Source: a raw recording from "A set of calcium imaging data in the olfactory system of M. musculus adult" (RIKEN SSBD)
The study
In vivo two-photon GCaMP calcium imaging of the adult mouse olfactory system, covering sensory neuron cell bodies, their axon terminals in olfactory bulb glomeruli, and mitral/tufted cells. The experiments compare activity during nasal airflow and during odors at several dilutions.

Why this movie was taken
It is one of a series of repeated trials at airflow rates 100, 200 and 300 in one field (posterior3); this is rate 300 (probably mL/min), trial 4. GCaMP (variant not recorded) reports calcium in olfactory sensory neuron axon terminals in glomeruli. Both panels show the same 509 x 509 µm field (1.99 µm per pixel). Left: fluorescence in gray. Right: dF/F against the mean of 0-9 s, with 4 µm blur: black no change, red to yellow to white increases (+12%, +32%, +60% or more), blue to cyan decreases (-10%, -20%). 104 frames, 0.429 s apart, 3-frame running mean, 0.0 to 44.2 s. Stimulus times are not recorded; onset near 13 s is only inferred from sampled trials of the series, and the end is unknown. There is no breathing trace and no motion or bleaching correction. The scan is too slow to resolve sniffs; fast flicker or banding may be aliasing.

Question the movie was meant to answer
Does calcium in the sensory axon terminals change during nasal airflow, and if so where and when?

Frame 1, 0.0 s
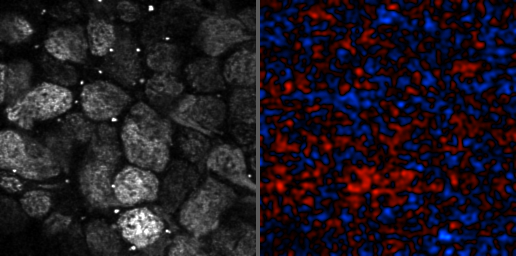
The olfactory sensory axons fill tightly packed glomeruli, mostly about 60 to 110 µm across, on the surface of the olfactory bulb. From other work, each sensory neuron in the nose expresses one odorant receptor type, and axons sharing a receptor converge on the same few glomeruli, so each rounded territory here is probably one receptor channel. Spikes arriving from the nose open voltage-gated calcium channels in the terminals, and the calcium that enters triggers glutamate release onto mitral, tufted and periglomerular cells; local GABA and dopamine can damp that entry. GCaMP therefore reports presynaptic input. Some glomeruli taper into fibrous strands, probably axon bundles entering them. Resting brightness differs severalfold between neighbours, which could reflect GCaMP level, axon density, depth or resting calcium, so it does not rank activity.

The experiment asks whether airflow drives these terminals. Many sensory neurons are known to respond to pressure as well as odor, through the same cAMP pathway, although stronger flow could also carry trace odors.

The terminals are now in their baseline state: small rises and falls are intermixed and mostly ignore glomerular borders. A weak elevation crosses several glomeruli and the gaps between them as a horizontal band, which fits aliased breathing or motion better than one receptor channel firing.

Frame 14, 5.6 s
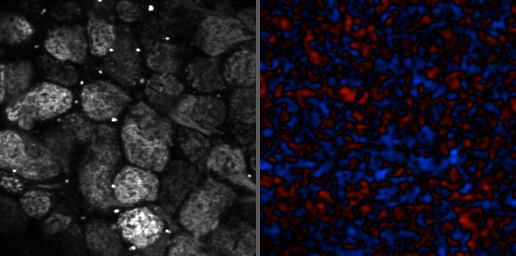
The sensory terminals remain at baseline, and no glomerulus mounts a sustained calcium rise of its own. The weak elevation seen at the start lasts until about 1.7 s, mainly over two adjoining glomeruli, one elongated and one round. It fades by 2.6 s, and the area then sits slightly below its mean from about 3.9 s, along with neighbouring tissue.

At 0.9 s the elevation ended near the outer borders of this pair, so my earlier reading of a border-crossing band was too firm. Part of it may be real presynaptic calcium from breathing-driven or spontaneous spikes, cleared by pumps and exchangers. Its horizontal streaks and small size still allow aliased breathing or slight motion.

The later dip need not mean inhibition: the reference average includes the early high seconds, so a small decline, bleaching included, would read as negative. The glomeruli keep their shape and relative resting brightness, giving a usable reference for airflow.

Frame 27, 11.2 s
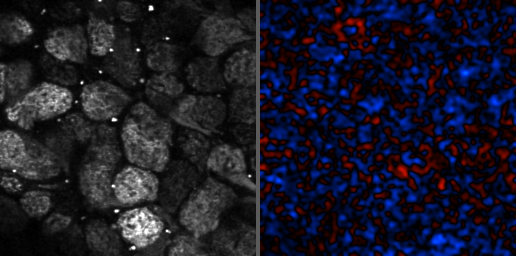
The sensory terminals stay at baseline, with no glomerulus building a sustained calcium rise before the inferred airflow onset near 13 s. At 7.3 s a faint rise covers a round mid-field glomerulus and part of the large one beside it, and it is gone by 8.6 s. It could be a short burst of spontaneous or breathing-driven spikes whose calcium the terminals then cleared, but it is barely above the flicker.

At 9.4 to 10.3 s GCaMP signal dips slightly across most glomeruli and the tissue between them, then partly recovers by 11.2 s. A loss that ignores receptor channels is more likely a small focus shift, a blood-volume change or aliased breathing than presynaptic inhibition, which should be confined to the terminals. Partial recovery argues against bleaching alone. Airflow-driven input should therefore be sought as rises that fill individual glomeruli and persist.

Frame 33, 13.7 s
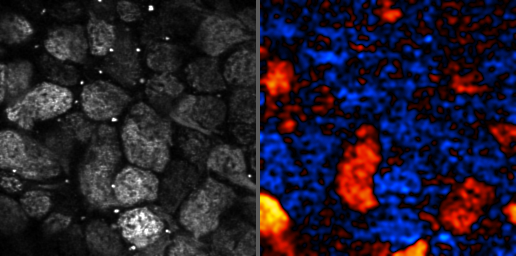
Sensory input is now arriving in selected receptor channels, and calcium climbs in their axon terminals within about a second. A dim glomerulus at the lower-left edge rises first, to about +15% at 13.3 s while the others are still at baseline. By 13.7 s it averages near +30%, and the elongated mid-field glomerulus (+11%), the large lower-right one (+7%), the upper left-edge one (+13%) and several at the margins (up to about +20%) have joined. The rises stop at glomerular borders, as expected if spikes open calcium channels in axons sharing a receptor; motion would not choose glomeruli this way.

The timing fits airflow beginning near 13 s. Whether pressure or trace odor drives the neurons cannot be told. The early leader is probably about one scan ahead of the rest: the running mean blurs all channels alike, and the same glomerulus leads in other trials of this field. Its neurons may sit where flow reaches first, or be more sensitive.

The central pair, among the brightest glomeruli at rest, does not rise, so resting brightness does not predict recruitment. The round one beside the elongated responder is slightly below baseline, but so is much of the field, so lateral inhibition is not established.

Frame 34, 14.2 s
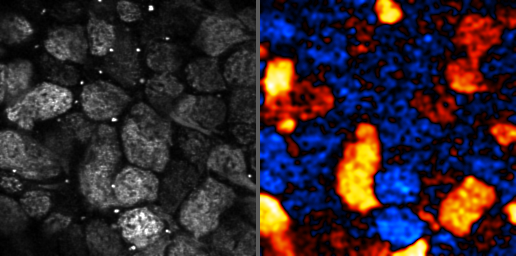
Calcium keeps climbing in the activated terminals, and more receptor channels are joining. The elongated and large lower-right glomeruli more than double their rises, to about +28% and +23%, and the upper left-edge one and those at the top and bottom margins climb faster still, to about +30 to +45%. The early leader at the lower-left edge is still rising, to about +40%. The large upper-right glomerulus now rises to about +9% and the dim one below it to +14%; these later channels may have weaker drive that takes longer to emerge from noise.

The bright resting glomerulus at mid-left now rises weakly, by about 5%, so bright resting signal does not rule out a response.

The round glomerulus beside the elongated responder and the brightest one below it now show dips, near -10%, filling their outlines. This strengthens the case for channel-specific suppression, through reduced spiking in the nose or GABA and dopamine acting on terminals. Bleaching or a high early reference could still contribute.

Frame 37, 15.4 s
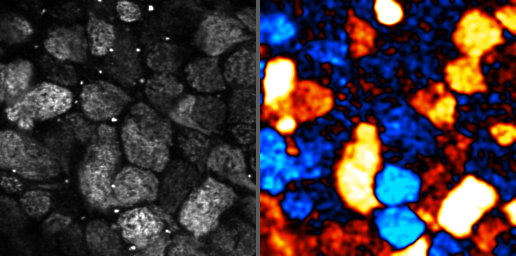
The sensory input is now splitting into channels with different time courses. Terminal calcium in the upper left-edge glomerulus and one at the top margin reaches the +60% display limit by about 14.6 to 15.0 s, followed by the large lower-right one, and the upper-right pair climbs to roughly +30 to +40%. The elongated one levels off near +50%, where calcium entry and clearance probably balance. The early leader at the lower-left edge falls from about +40% to near +10% while the others climb, so it is transient rather than merely saturating. Receptor adaptation in the nose or presynaptic feedback could explain this, as could a brief odor pulse.

The suppressed pair deepens to nearly -20% within their outlines, and weaker dips, about -5 to -12%, mark the large left-edge glomerulus, a small one below it and one near the upper-left corner. This is too fast and selective for bleaching or an early-reference offset. These terminals probably had ongoing calcium entry that airflow reduced, by lowering spiking in the nose or through GABA and dopamine. Since some dips lie away from the strongest responders, inhibition by adjacent glomeruli alone is not a sufficient explanation.

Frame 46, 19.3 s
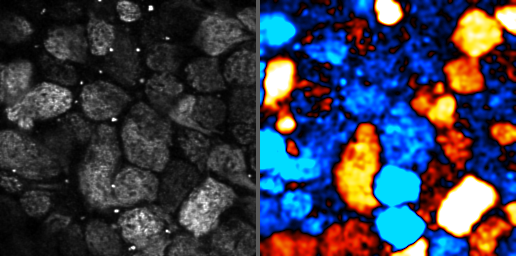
Airflow input has passed its rising phase: some receptor channels sustain their calcium while others adapt. Terminals in the large lower-right glomerulus and the upper left-edge one stay near or above +60%, so spikes must keep arriving to offset clearance. The elongated glomerulus sags from about +50% to +30%, and the bright mid-left one slips from about +15% to baseline by 19.3 s. Such unequal fading would fit receptor adaptation in the nose or presynaptic feedback of different strength, and makes one shared decay an unlikely cause.

The early leader at the lower-left edge goes further: its rise is gone by 16.3 s and calcium then falls to about -11%. One receptor channel can thus be excited first and suppressed afterward, as expected if adaptation or presynaptic inhibition cuts into its ongoing activity.

Suppression keeps growing elsewhere. The central pair reaches the -20% display limit by 17.2 s, so further deepening is hidden there, and the large left-edge and upper-left glomeruli follow by about 18 to 19 s. This persistence suggests a sustained loss of calcium entry. The glomerulus above the pair and the round mid-field one drift to roughly -10%; tissue between glomeruli is only 1 to 2% down, so bleaching, blood volume or focus can explain just a small part of these dips.

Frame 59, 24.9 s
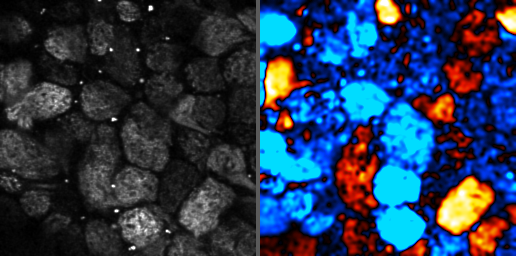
Sensory drive to the activated terminals probably drops abruptly near the end of this interval. Until about 23.2 s most activated channels hold a plateau or sag slowly; then calcium falls in nearly all of them together, fastest near 24 s. By 24.9 s the upper-right glomerulus has gone from about +30% to +6%, the elongated one from +23% to +10%, and the large lower-right one from above +60% to roughly +40%. This shared break fits airflow ending near 23 to 24 s, with pumps and exchangers clearing calcium as spiking falls, better than adaptation, which earlier ran at different rates across channels. Other trials of this field break at the same time, as a scheduled stimulus would make them.

The suppressed channels do not recover. Instead, the round mid-field glomerulus drops from about -13% to -20%, and a small upper oval one, which had risen to about +15% early in the flow and faded to zero by 22.7 s, plunges to -18%. These drops fill glomerular outlines, so in these channels focus, blood volume or bleaching now looks less sufficient. Flow offset may have removed residual drive and exposed adaptation or lingering presynaptic inhibition.

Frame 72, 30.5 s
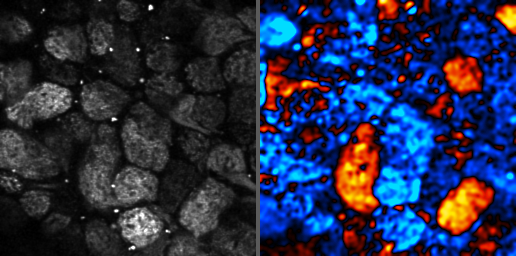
The sensory terminals are now relaxing toward baseline, but each receptor channel does so differently. Calcium in the large upper-right glomerulus crosses baseline by 25.7 s and settles at about -6 to -8%, so a strongly driven channel is left slightly suppressed, as adaptation or lingering inhibition would do. The upper left-edge one falls from about +36% to +8%. The lower-right one drops to about +20% by 28.8 s and then holds. GCaMP and calcium pumps usually clear within a second or so, so spikes probably continue in that channel.

Suppression lifts over several seconds. The left-edge and round mid-field glomeruli recover to about -10 to -12%, and the small upper oval one to -10%. The lower member of the central pair starts recovering by about 26.6 s and the upper one by 28.8 s; the upper-left one lags near -18%. This reversibility argues against bleaching as the main cause.

Meanwhile the elongated glomerulus climbs from about +10% to +19% by 28.8 s, and the dim upper-right one from about +8% to +16%. Their earlier dip may reflect a transient inhibition that has now waned, unmasking persistent drive; an offset response or lingering odor could also explain it. A focus shift would not explain the opposite changes.

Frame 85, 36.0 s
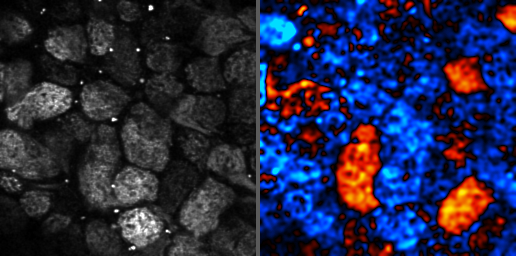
The receptor channels now settle into two slow states: a few terminals hold raised calcium while most suppressed ones drift back toward baseline. The lower-right and elongated glomeruli stay near +20% and +17%, the dim upper-right one stays near +15%, and one cut off by the upper-right corner eases from about +34% to +20%. Such plateaus, long after the inferred flow offset, outlast normal calcium clearance, so their sensory axons probably keep firing, perhaps because odor lingers or some flow continues. A brief offset burst now looks less likely for the elongated channel.

Mainly after 32 s, the upper member of the central pair recovers from about -17% to -10%, catching up with its partner, while the upper-left glomerulus lags near -16%, so release from suppression is channel-specific. The round member recovers although its elongated neighbour stays active, which weakens direct inhibition by that neighbour as the main cause. Resumption of spontaneous firing in the nose, or slowly waning presynaptic inhibition, remains possible. The upper left-edge terminals fade to near baseline, and the bright mid-left glomerulus becomes weakly positive, about +4%.

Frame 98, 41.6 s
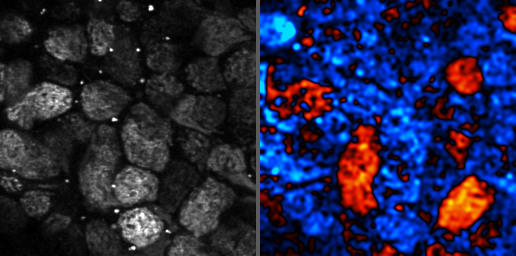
The receptor channels are close to a new steady state, and calcium changes little in most terminals. The lower-right glomerulus holds near +20%, while the elongated one eases from about +17% to +13% and the dim upper-right one from about +15% to +11%. Decay over many seconds is far slower than calcium clearance, so these axons probably still fire, at rates that fall at different speeds. Slow loss of odor molecules from the mucus, or receptor adaptation, would fit.

The bright mid-left glomerulus stays positive, at about +5%, most strongly in its interior. Weak renewed input is possible. In-plane drift of well under a micrometre can account for only part of the unevenness, though a change in depth cannot be excluded.

Recovery from suppression has nearly stalled: the upper-left terminals stay near -15%, and the central pair stays at about -5 to -10%. The tissue between glomeruli sits at a steady -3%, so bleaching or focus drift can account for only that much. Reduced spiking or lasting presynaptic inhibition remains plausible for the rest, most clearly in the upper-left channel.

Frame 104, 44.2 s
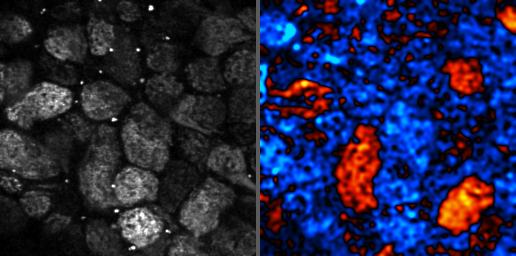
The sensory terminals end the recording in a slow, channel-specific relaxation, not at full baseline. Calcium stays near +16 to +19% in the lower-right glomerulus and the one cut off by the upper-right corner, and at about +10% in the elongated and dim upper-right ones, so their axons probably still receive weak drive about 20 s after the inferred flow offset. A small, dim glomerulus between the two right-hand responders sinks from about +6% to +1%, but it made a similar dip near 40 s and returned, so this is not evidence that its input has ended.

The upper-left terminals continue the gradual recovery they have shown since about 30 s, reaching about -12%, with the remaining dip now patchy. The central pair does not recover further. The bright mid-left glomerulus fades slightly, to about +3 to +4%, across its interior as well as its margins, so weak input, a small change in depth or slight drift all remain possible there.

Overall, this trial shows calcium rising in some receptor channels and falling in others around the inferred airflow, but cannot separate pressure from trace odor.

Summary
Olfactory sensory axons that share a receptor converge on common glomeruli, where spikes admit calcium and trigger glutamate release. Each glomerulus is therefore probably one receptor channel.

Until about 13 s, the terminals showed only small, mostly unselective fluctuations. From 13.3 s calcium rose in selected glomeruli, and by about 15 s the large lower-right one reached +60%. The early lower-left leader faded within about two seconds and then fell below baseline, whereas the elongated glomerulus plateaued near +50% and sagged to about +25%. By 14.2 s other channels were clearly losing calcium; the central pair reached the -20% display limit by 17.2 s.

Between about 23.5 and 25 s most raised channels fell together, probably because airflow ended. Recovery then diverged. The large upper-right glomerulus crossed baseline by 25.7 s and stayed slightly below it, the elongated one rebounded from about +10% to +19% by 28.8 s, and most suppression lifted over several seconds, the upper-left glomerulus last. At 44.2 s the lower-right, elongated, dim upper-right and upper-right corner terminals were still raised by about 10 to 20%, probably through continued weak firing.

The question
Mostly answered. Terminal calcium clearly changes, in both directions and within glomerular borders. Rises appear at 13.7 s in the lower-left, elongated, lower-right and several marginal glomeruli. By 19.3 s the upper-right group has joined, while the central pair, left-edge and upper-left glomeruli are deeply reduced. Most rises have shrunk by 30.5 s, and four clear ones remain at 44.2 s.

The stimulus times are still inferred, but the other three trials at this rate give nearly the same map (correlation 0.92 to 0.97) with the steepest rise near 13.9 s and the steepest fall near 24.2 s, as a fixed airflow period would. One trial at rate 200 gives a similar map and one at rate 100 weaker rises, while the central pair is still suppressed at both; more trials are needed to establish rate dependence. Pressure and trace odor cannot be separated. Slow drift or bleaching could explain a dip of about 3%, but not deep, reversible ones confined to glomeruli.

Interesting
1. Several deeply suppressed glomeruli, including the central pair, were bright at rest. Their axons may fire tonically and lose that drive during flow. Suppression is sure, since it repeats across trials; the tonic explanation is a guess, since the bright mid-left glomerulus differed. In awake mice, spontaneous and airflow-driven spikes of sensory neurons do help set glomerulus-specific basal activity [PMC13116878]. Blocking GABA-B and D2 receptors, and imaging sensory cell bodies, would separate terminal inhibition from reduced spiking in the nose.

2. The elongated glomerulus rebounded after the inferred offset, also in the other three trials at this rate, and a few channels stayed raised for about 20 s. The persistence is clear; lingering odor, continued firing or waning inhibition could cause it. Timed flow with filtered air, a photoionization detector and a faster indicator would help.

3. At 19.3 s, in what resembles one right-of-center glomerulus, the tapering, fibrous side brightened strongly, to above +40%, while its dim partner stayed near baseline. Two receptor channels may abut there, or the signal may lie in an entering axon bundle. The functional split is clear; its anatomy is not. A z-stack, an odor panel and receptor-tagged axons could resolve it.

